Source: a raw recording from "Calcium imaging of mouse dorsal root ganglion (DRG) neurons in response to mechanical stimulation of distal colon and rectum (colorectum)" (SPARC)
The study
The authors keep mouse colorectum, spinal nerves and DRGs connected ex vivo, apply mechanical and chemical stimuli to the colorectum, and image DRG neurons to characterise colorectal afferents and map where they lie.

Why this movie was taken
It is one of many recordings made to survey responses ganglion by ganglion, and was not chosen for what it shows. It films the S1 DRG of mouse 20200825 (zymosan group). VGLUT2 sensory neurons express GCaMP6f (brighter when calcium rises); widefield. The stimulus, read from the file name, is probably graded colorectal distension (15 to 60 mmHg); onset times are not recorded. Only a small share of a ganglion's neurons serve the colon. Left: fluorescence as deposited, reduced in size. Right: same field, aligned, each spot's rise over its baseline relative to its surroundings (black none, white 6%), lightly smoothed; it hides whole-field changes, and movement, focus shifts, debris or dust can light it up. 175 frames, one in 7 of 1225, so brief events may be missed. No time stamps (complete recordings in this series last about 30 to 35 s); scale unknown.

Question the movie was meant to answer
Do any neurons in this ganglion change their calcium signal during the recording, and if so, where and when?

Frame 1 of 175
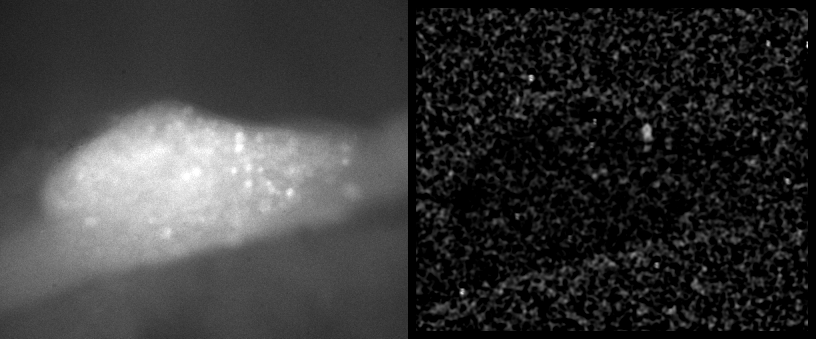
This S1 ganglion packs the cell bodies of sensory neurons between a peripheral nerve and a dorsal root. Each pseudounipolar neuron sends one axon branch to its target tissue and another to the spinal cord. Colorectal stretch opens mechanically gated channels in the endings of a small subset, and spikes travelling along the axon can invade the soma, where voltage-gated channels admit calcium. GCaMP6f then brightens within a fraction of a second and fades more slowly as calcium is cleared. The experiment probably asks which neurons respond to graded distension, in a zymosan-group mouse whose afferents may be sensitised.

At the start, most of the ganglion is near its baseline. Many somata glow steadily, most distinctly where the ganglion tapers toward one of its nerve trunks, but resting brightness also reflects GCaMP level and depth, so it does not show firing. One spot stands out in the relative-change map: it overlies a bright soma near the ganglion's margin, at the start of that taper, and is already above its baseline. This neuron may be spontaneously active or caught during an earlier response; a small shift of so bright a cell could look similar. One frame cannot decide, nor tie it to distension.

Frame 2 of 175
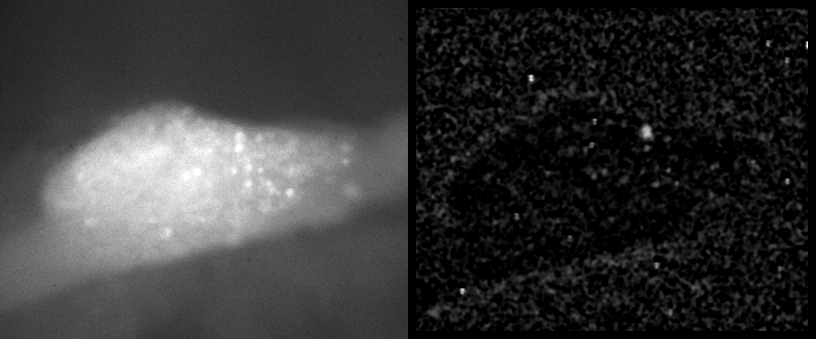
The ganglion shows no new activity over this interval, which is probably about 0.2 s if the recording lasts as long as others in the series. The marginal neuron at the start of the taper is still above its baseline, with no clear rise or fall. GCaMP6f typically takes several tenths of a second or more to dim after a burst of spikes, so a soma still clearing calcium, or one kept loaded by continued firing, would look much the same now. Persistence makes a one-frame flicker less likely, but a small lasting displacement of this bright cell remains possible; a later decline while its neighbours stay steady would favour calcium.

The other somata, including the bright cluster in the taper, show no convincing rise. The tiny sharp points scattered both over the ganglion and outside it are probably dust or camera defects, so they do not count as responding neurons.

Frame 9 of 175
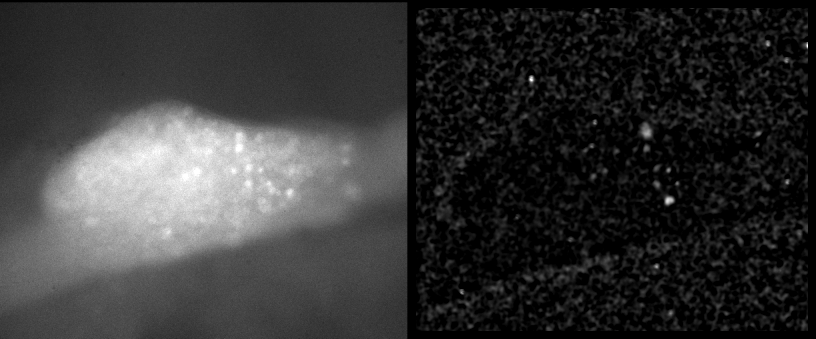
A second neuron has probably begun to fire, this one among the bright somata of the taper. It stays at baseline for most of the interval, rises faintly one sampled frame ago and now stands out clearly. A climb over roughly 0.2 to 0.4 s, confined to one soma-sized spot, fits a burst of spikes invading the cell body and opening its voltage-gated calcium channels faster than calcium can be cleared.

Several smaller spots among neighbouring somata also strengthen slightly. The ganglion jolts a little at the same moment, and bright cells would then show such edges, so I would not count them yet. The jolt may mark the first distension step: no onset was recorded here, but a second recording of this ganglion, and one of another S1 ganglion under known graded distension, jolt within a sampled frame of this moment. In the second recording the same soma also brightens, more weakly although that jolt is about twice as large, which favours an onset burst over displacement. The link to distension remains an inference.

The marginal neuron remains above baseline without a clear decline, so its status is still unresolved.

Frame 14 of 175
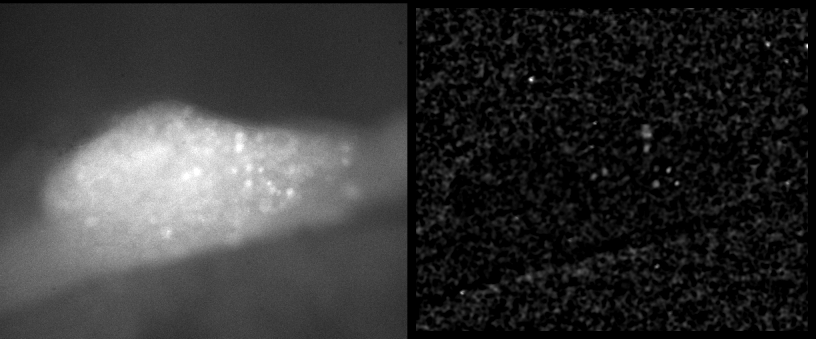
The second neuron, in the taper, has probably finished a brief burst and cleared its calcium. Its signal holds for one more sampled frame, falls to just over half, then a quarter, and is near baseline about 0.6 s after its peak if timing matches the series. With so short a load, pumps, exchangers and mitochondria could restore resting calcium quickly. In this kind of preparation GCaMP6f separates single spikes at up to 4 Hz (PMC6513768), so such a decay is ordinary for one or a few spikes. The ganglion stays displaced while the signal falls, so calcium is a better reading than movement.

The marginal neuron now dims gradually without vanishing, consistent with slow clearance after earlier activity, although its patchy outline keeps displacement possible. Smaller spots among the taper somata barely change and still do not count as responses. Two spots on somata near the trunk brighten and fade together just after the shift, so movement probably explains them.

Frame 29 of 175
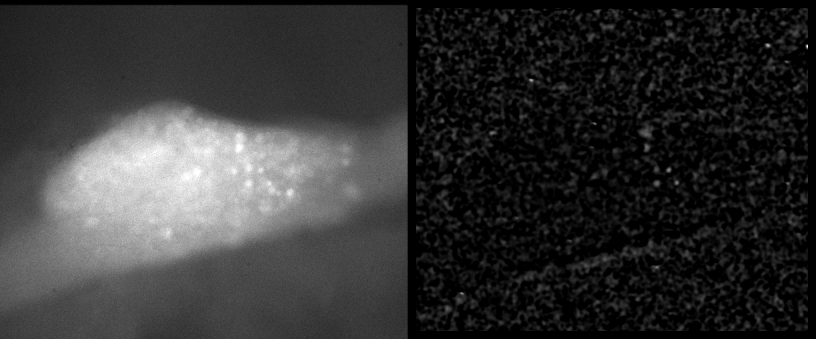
The ganglion shows no convincing new firing over this interval, roughly 2.5 to 3 s if timing matches the series. The neuron in the taper that probably fired earlier shows no clear second burst; one faint spot among the taper somata lasts a single sampled frame, so I do not count it.

The marginal signal weakens slowly but persists, and it is better read as two adjoining somata than as the single neuron I described. Both could be clearing calcium slowly or still firing at a low rate. However, several small bright taper somata also stay above baseline with little change, and a sharp speck outside the ganglion fades over the same period. Since that speck holds no neuron, slow drift or bleaching probably explains part of the decline, which weakens my earlier case for calcium clearance. A fresh, abrupt rise in one of these somata alone would be stronger evidence of spiking.

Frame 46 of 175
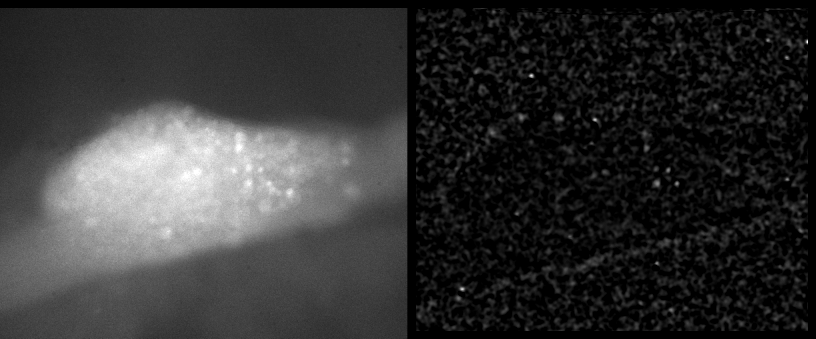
A neuron in the broad body of the ganglion may have fired weakly near the end of this interval. Its soma rises above background from frame 41, peaks faintly about 0.6 s later and is nearly gone 0.4 s after that, if timing matches the series. A few spikes would load and clear calcium on that scale, but the rise is small and follows a jolt of the ganglion at frames 40 to 41, so I hold it as possible. Other recordings of S1 ganglia in this series jolt at the same moment, which suggests a timed event, perhaps the second distension step.

The two adjoining marginal somata change in opposite directions at that jolt: the outer one, fading until then, drops almost to background, while the inner one, which had been weakening, abruptly strengthens and then slips back. Displacement explains this simultaneous split better than separate calcium histories.

Several faint spots appear together along the convex margin at the end. Joint onset at an edge suggests movement or a focus change more than recruitment; persistence once the tissue settles would favour firing. The small taper somata stay slightly raised with only minor fluctuations.

The speck outside the ganglion, whose fading I took as a sign of drift or bleaching, has brightened again, so it no longer supports bleaching as the cause of the marginal decline.

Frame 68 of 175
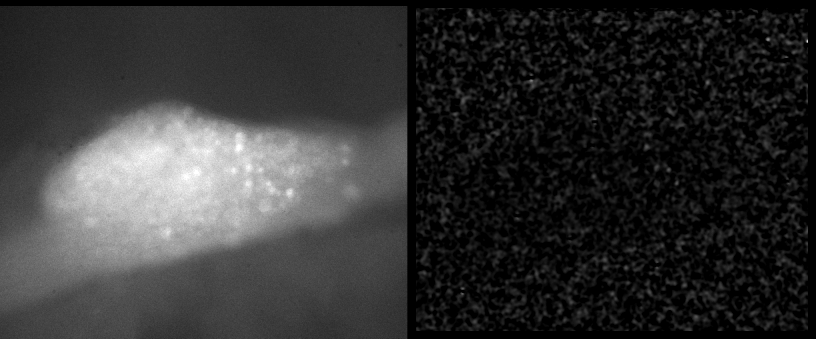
The neuron in the broad body of the ganglion, away from the taper, has probably fired a clear short burst, stronger than its faint rise just before. Its soma reappears near frame 50, strengthens to a peak at frame 54 and is back near background by frame 58, about 1.6 s in all if timing matches the series. Neighbouring tissue does not brighten with it, so a brief calcium entry followed by rapid clearance fits better than a shift. The ganglion stays displaced throughout, so a held distension step is a possible cause, though unproven.

A soma-sized spot at the lower margin flickers weakly around frame 52 and again at frames 64 to 65, when it is compact and lies just inside the edge. A neuron firing a few spikes could do this. The second flicker starts just before the tissue begins to move back, so I leave it unconfirmed.

The faint spots along the convex margin vanished promptly, favouring movement over recruitment. The inner marginal soma also fades, unevenly. By the end the small taper spots and the specks outside the ganglion dim together as the tissue shifts. Neurons and debris cannot share a calcium decline, so much of the persistent elevation I treated as possible slow clearance was probably displacement or alignment error.

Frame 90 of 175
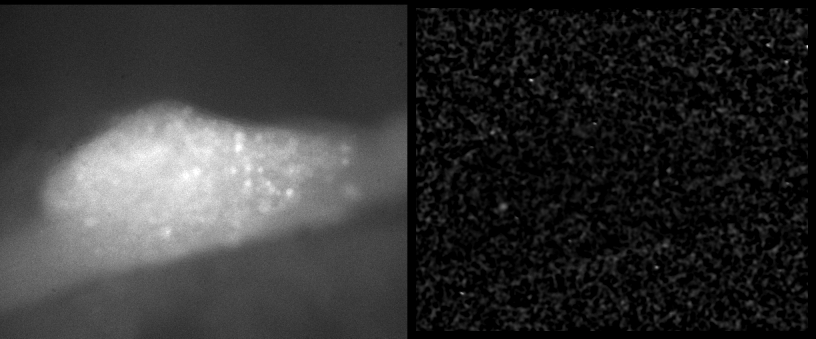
Two neurons in the broad body of the ganglion probably fire in turn. The first, near the middle of the body, is barely detectable at the start, appears clearly within about 0.8 s if timing matches the series, strengthens to a peak near frame 74, and has faded most of the way back about 1 s later; the same soma flickers weakly once more around frames 83 to 84. It lies about four soma diameters from the body neuron that fired in the previous interval, so it is a different cell. Another soma, closer to the blunt end away from the taper, then rises faintly in two steps and is brighter at the end, so its calcium may still be climbing.

Each signal is soma-sized and rises without its neighbours, which favours a short burst of calcium entry over tissue movement. Their staggered timing could reflect different distension thresholds or spontaneous firing, and with no recorded onset time I cannot choose. A diffuse patch between the two events and a faint spot near the convex margin at the end are too weak to count. The marginal pair no longer stands out, while sharp specks outside the ganglion return, confirming that they are not neuronal.

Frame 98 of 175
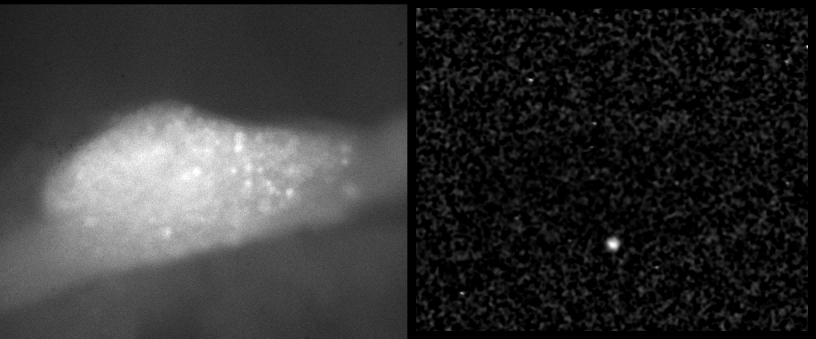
A neuron near the ganglion's lower margin, where the body begins to narrow into the taper, has very probably started firing. Its soma is near background early on, shows faintly about 0.6 to 0.8 s before the end if timing matches the series, and then climbs steeply to give the strongest signal in the recent part of the movie. Repeated spikes invading the cell body would admit calcium faster than it is cleared. The signal is compact, neighbouring tissue stays flat, and the sharp specks barely change, so movement is a poor explanation. Its calcium may still be rising, and distension remains an unproven cause.

The soma toward the blunt end dims over roughly a second into the background. I suggested its calcium might still be climbing, but it had already peaked; this gradual fall fits clearance. A faint mid-body spot also comes and goes, possibly a weak repeat of earlier activity there, but it is too dim to count.

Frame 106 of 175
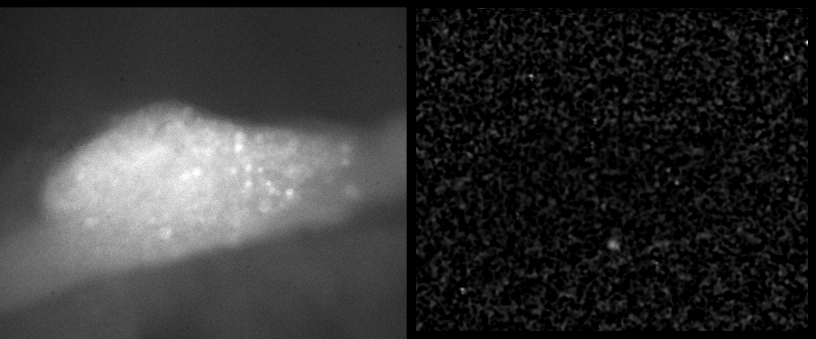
The neuron near the lower margin has very probably stopped its burst, or slowed it sharply, and is now clearing its calcium. Its soma brightens a little further, peaks about 0.6 s into the interval if timing matches the series, holds briefly, then dims step by step over roughly 0.8 s to a little under half its peak. While spikes kept arriving, calcium entry outpaced removal; once they thinned out, membrane pumps, exchangers and intracellular stores could draw the load down, with GCaMP6f's own unbinding adding some lag.

A smooth rise and fall in one fixed, soma-sized spot, with flat neighbours, makes this the most convincing response so far. The tissue shifts near the end, which may exaggerate the last of the fade, but the decline is already under way before that. The response has lasted about 2.6 s from its first faint rise and is not fully cleared; this alone does not reveal whether distension drove it. No other neuron joins in; the faint specks among the taper somata only flicker.

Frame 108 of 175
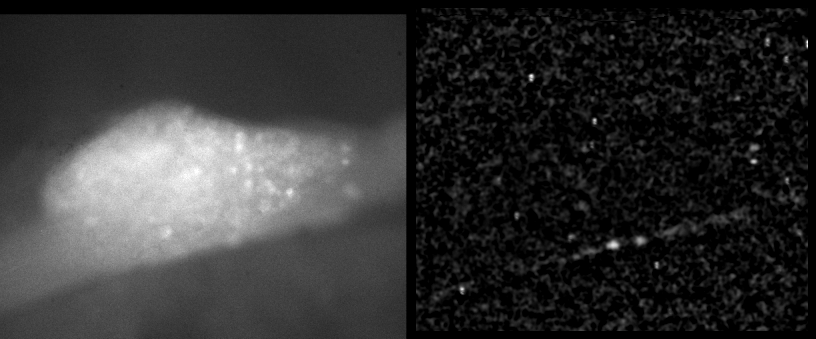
The whole ganglion jolts in these roughly 0.4 s, if timing matches the series, so most of the new signals do not show neurons being recruited. A continuous band lights up along the lower margin, where a small displacement puts bright tissue over what was dim background. Two somata near the trunk light up together, and specks outside the ganglion strengthen too. Spikes in separate neurons would not produce this joint pattern. A second recording of this ganglion jolts within a sampled frame of this moment, as does one of another S1 ganglion under known graded distension, so a pull through the attached nerves at the start of a distension step is a reasonable guess.

The neuron near the lower margin holds its residual signal, then brightens and flattens as the band forms, so a second burst cannot be separated from movement. A soma-sized spot beside it appears one sampled frame before the band is clear. It is probably a bright soma caught by the shift, because it also lights up, more strongly, in the second recording, where the jolt is about twice as large. A faint spot inside the lower body appears in the last frame; one frame cannot show whether it is firing. The lower-margin neuron's earlier burst came without such a band, so it remains credible.

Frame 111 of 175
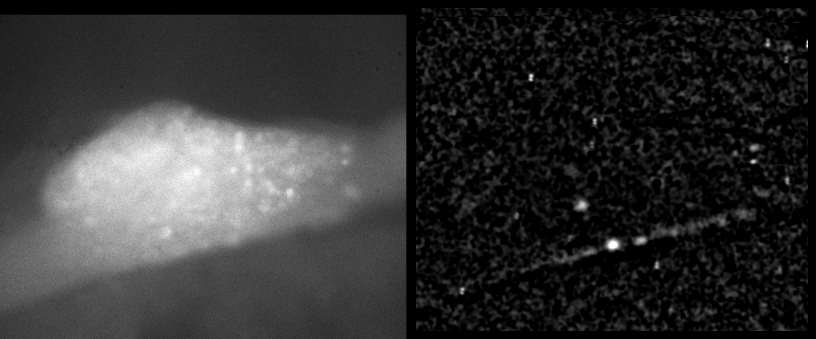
Two neurons have probably fired during this interval, roughly 0.5 to 0.6 s if timing matches the series, while the ganglion stays displaced. One lies inside the lower body, away from the edge. Its soma is barely detectable at first, is clear one sampled frame later, strengthens again and then levels off. This compact rise, with flat tissue around it, fits spikes admitting calcium faster than it is cleared. The shifted margin does not explain it well, although a local focus change remains possible.

The neuron on the lower margin brightens sharply in the first step, becomes rounder and holds, whereas the band along the edge changes far less. I said its second burst could not be separated from movement; renewed firing is now more likely, with displacement adding an unknown share. The spot beside it flattens into the band without a comparable rise, so it looks more like edge than neuron.

Near-simultaneous activity during a shift would suit a distension step exciting both afferents, but that is a guess.

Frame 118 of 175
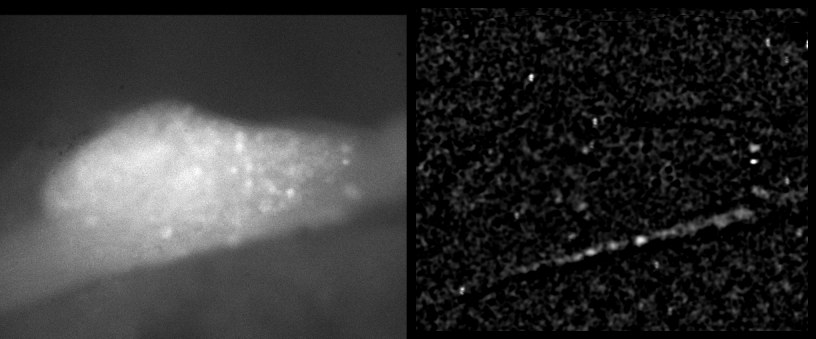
The lower-margin neuron has probably ended its burst and cleared most of its calcium, while the inner neuron settles at a lower level. The soma on the lower margin stays near its peak for about one sampled frame, then sinks into the edge band within roughly 0.6 to 1 s if timing matches the series. The inner soma falls more slowly and levels off at about half its peak. Once spikes stop, pumps, exchangers and mitochondria would remove the load; a plateau instead suggests slow clearance or continued firing at a reduced rate, as an adapting afferent does during a held stimulus, which is a guess here.

Meanwhile the ganglion stays displaced, and the margin band and the two somata near the trunk strengthen while both signals fall. That separation strengthens the case for renewed firing by the marginal neuron, although a focus change could have sped its fade or held up the inner plateau. The spot beside it persists with the band, still behaving like an edge. Another faint spot appears late in the middle of the body, where a neuron fired earlier, but it is too weak to count.

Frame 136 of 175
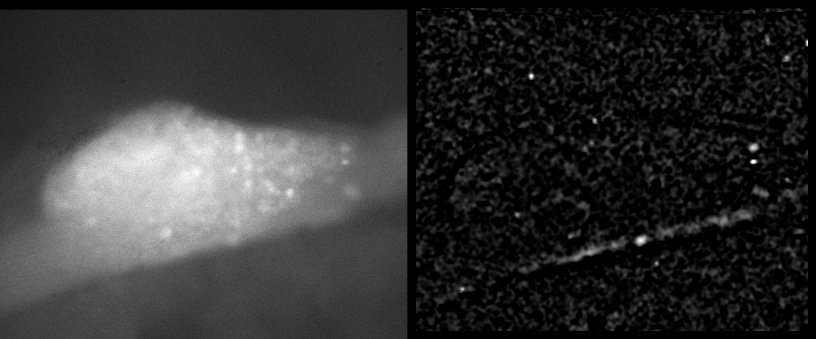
The neuron on the lower margin very probably fires another short burst, then clears its calcium. Its soma is hardly distinguishable from the edge band at first, begins to rise about 0.6 s into the interval if timing matches the series, peaks within another 0.6 s, and sinks back into the band over the following second. Meanwhile the band and the two somata near the trunk hold nearly steady, so displacement cannot easily explain the flare. Repeated short bursts separated by quiet gaps suit an afferent that fires intermittently, perhaps with pressure or contractions of the gut wall, but that is a guess.

The spot beside it stays bright while this neuron rises and falls, and weakens only slightly at the end. It could be a tonically active neuron, but a bright soma held out of alignment is likelier.

The inner body soma stays raised for most of the interval, with modest rises around frames 120, 125 and 131, then fades from about frame 133 as the tissue begins to move back. Low-rate firing throughout the displaced period, ending with it, would look like this. A soma held slightly out of focus could also share that end, although the margin and trunk signals do not show its ups and downs.

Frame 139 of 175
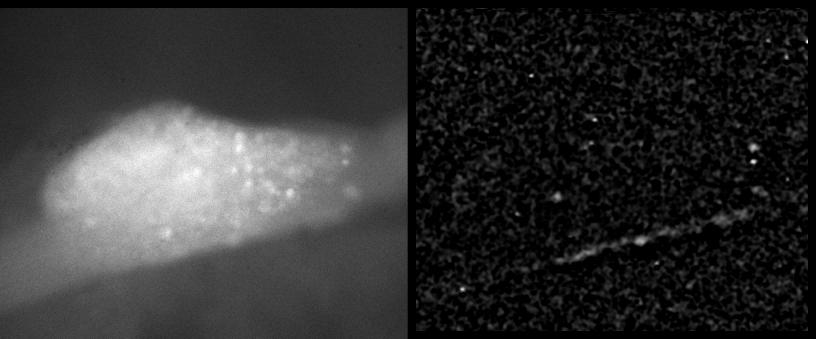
The neuron in the middle of the ganglion's broad body has probably started to fire again. Its soma is close to background at first, shows faintly one sampled frame before the end, and is brighter and compact in the last, a rise over roughly 0.4 s if timing matches the series. It sits at the place of the mid-body neuron that fired near frame 74, so this is most likely the same cell. Spikes invading the soma would admit calcium about this quickly. The surrounding tissue stays flat and the lower-margin band weakens slightly meanwhile, so greater displacement explains it poorly, though a local focus change remains possible.

The inner body soma sinks to background as the tissue returns, which fits either the end of its firing or recovered alignment. The spot beside the lower-margin neuron dims step by step as the band weakens. This shared decline fits tissue settling back better than clearance in a tonically active neuron, although the spot fades more. The lower-margin neuron itself stays lost in the band, with no new burst.

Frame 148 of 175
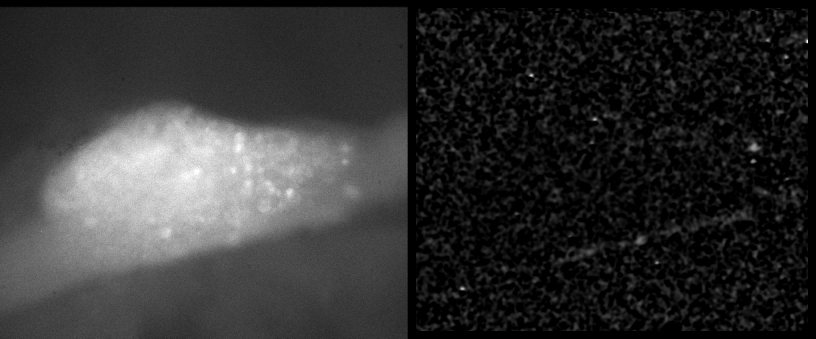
The neuron in the middle of the ganglion's body has probably ended its burst and cleared its calcium. Its soma is already weaker about 0.4 s into the interval if timing matches the series, fainter a sampled frame later and less than half its peak by about 0.8 s. The lower-margin band weakens much less during that fall, so the stepwise decay fits pumps and exchangers removing a small load better than tissue resettling. A faint trace returns at the same soma around frame 146; a few more spikes could do this, but it is too weak to count as a second burst.

The lower-margin neuron stays quiet: its signal only sinks with the edge and shows no rise of its own. The compact spot that still stands out on the margin is the one beside it, which dips and partly recovers without a sustained rise, giving no new support for tonic firing. The band itself weakens over the second half, and the smaller trunk soma dims as well, consistent with the ganglion moving back toward its starting position.

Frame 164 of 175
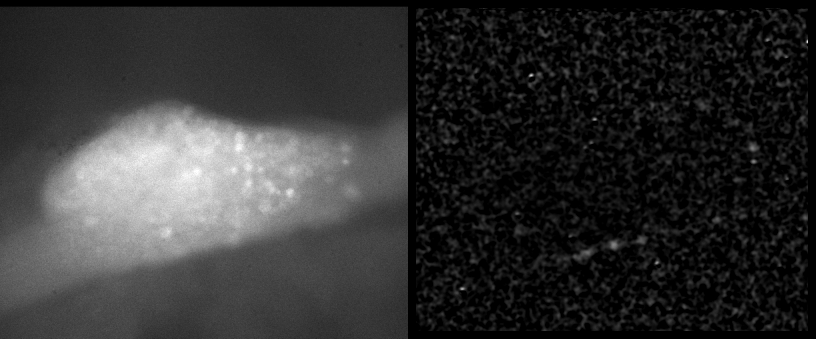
The neuron on the lower margin has probably started another short burst. Its soma cannot be told from the edge for most of this interval, then stands out compactly at the end, a rise within about 0.6 s if timing matches the series. Spikes invading the cell body would load it with calcium that fast. The margin band toward the trunk has meanwhile faded almost away and the two trunk somata hold or dim slightly, so a growing shift of the whole ganglion explains the rise poorly. Local movement remains possible, because a short stretch of edge beside the soma brightens too; a smooth decay would favour calcium.

The spot beside this neuron persists while most of the band fades. It shows no distinct rise, and a bright soma left slightly out of place would do the same, as it does in the second recording of this ganglion. An elongated patch farther along the margin brightens midway and promptly weakens, more like edge than soma. The mid-body neurons stay quiet apart from a faint early flicker.

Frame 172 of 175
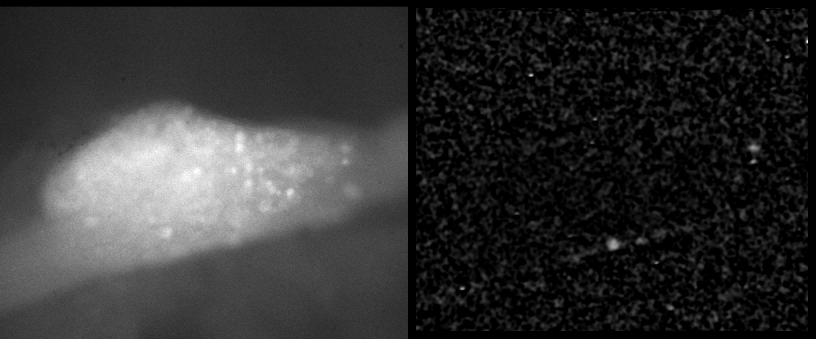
The neuron on the lower margin has probably fired its latest burst, partly cleared the calcium, and may be starting again. Its soma strengthens to a compact peak about 0.6 to 0.8 s into the interval if timing matches the series, dims over the next few tenths of a second without reaching background, then brightens again in the last frame. A second volley arriving before pumps and exchangers finish clearing the first load would do this, but one frame does not establish it.

The short stretch of edge beside the soma does not strengthen as the soma rises, which weakens local displacement as the cause. A small focus or position change may return: the larger trunk soma brightens and a faint margin band reappears toward the trunk. That trunk soma keeps brightening while the marginal neuron dims, so the signals are not simply moving together, though displacement may inflate the peak. The neighbouring spot only wavers, and the mid-body neurons remain quiet.

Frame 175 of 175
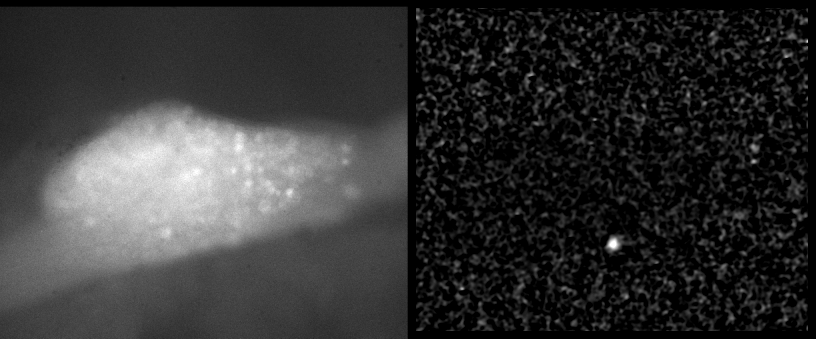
The neuron on the lower margin very probably fires again before its earlier load is cleared, so the possible second volley now looks real. Its soma brightens at each sampled step, over roughly 0.5 to 0.6 s if timing matches the series, and ends at about three quarters of its first strong burst. Meanwhile the two trunk somata hold steady, the ganglion does not shift and the edge around the soma does not grow, so movement explains this rise poorly. Calcium entry is probably still outpacing removal when the recording stops. The map is grainier in the last frame, so that final step may be exaggerated, but the climb began earlier.

The neighbouring spot fades meanwhile, so it does not share this neuron's activity.

Overall, this neuron is the clearest responder, bursting repeatedly in the second half of the movie after weak flickers; several body neurons and one taper neuron probably fired briefer or weaker signals. The jolts shared with other S1 recordings suggest when distension steps occurred, but without recorded onsets distension-evoked and spontaneous firing cannot be firmly separated.

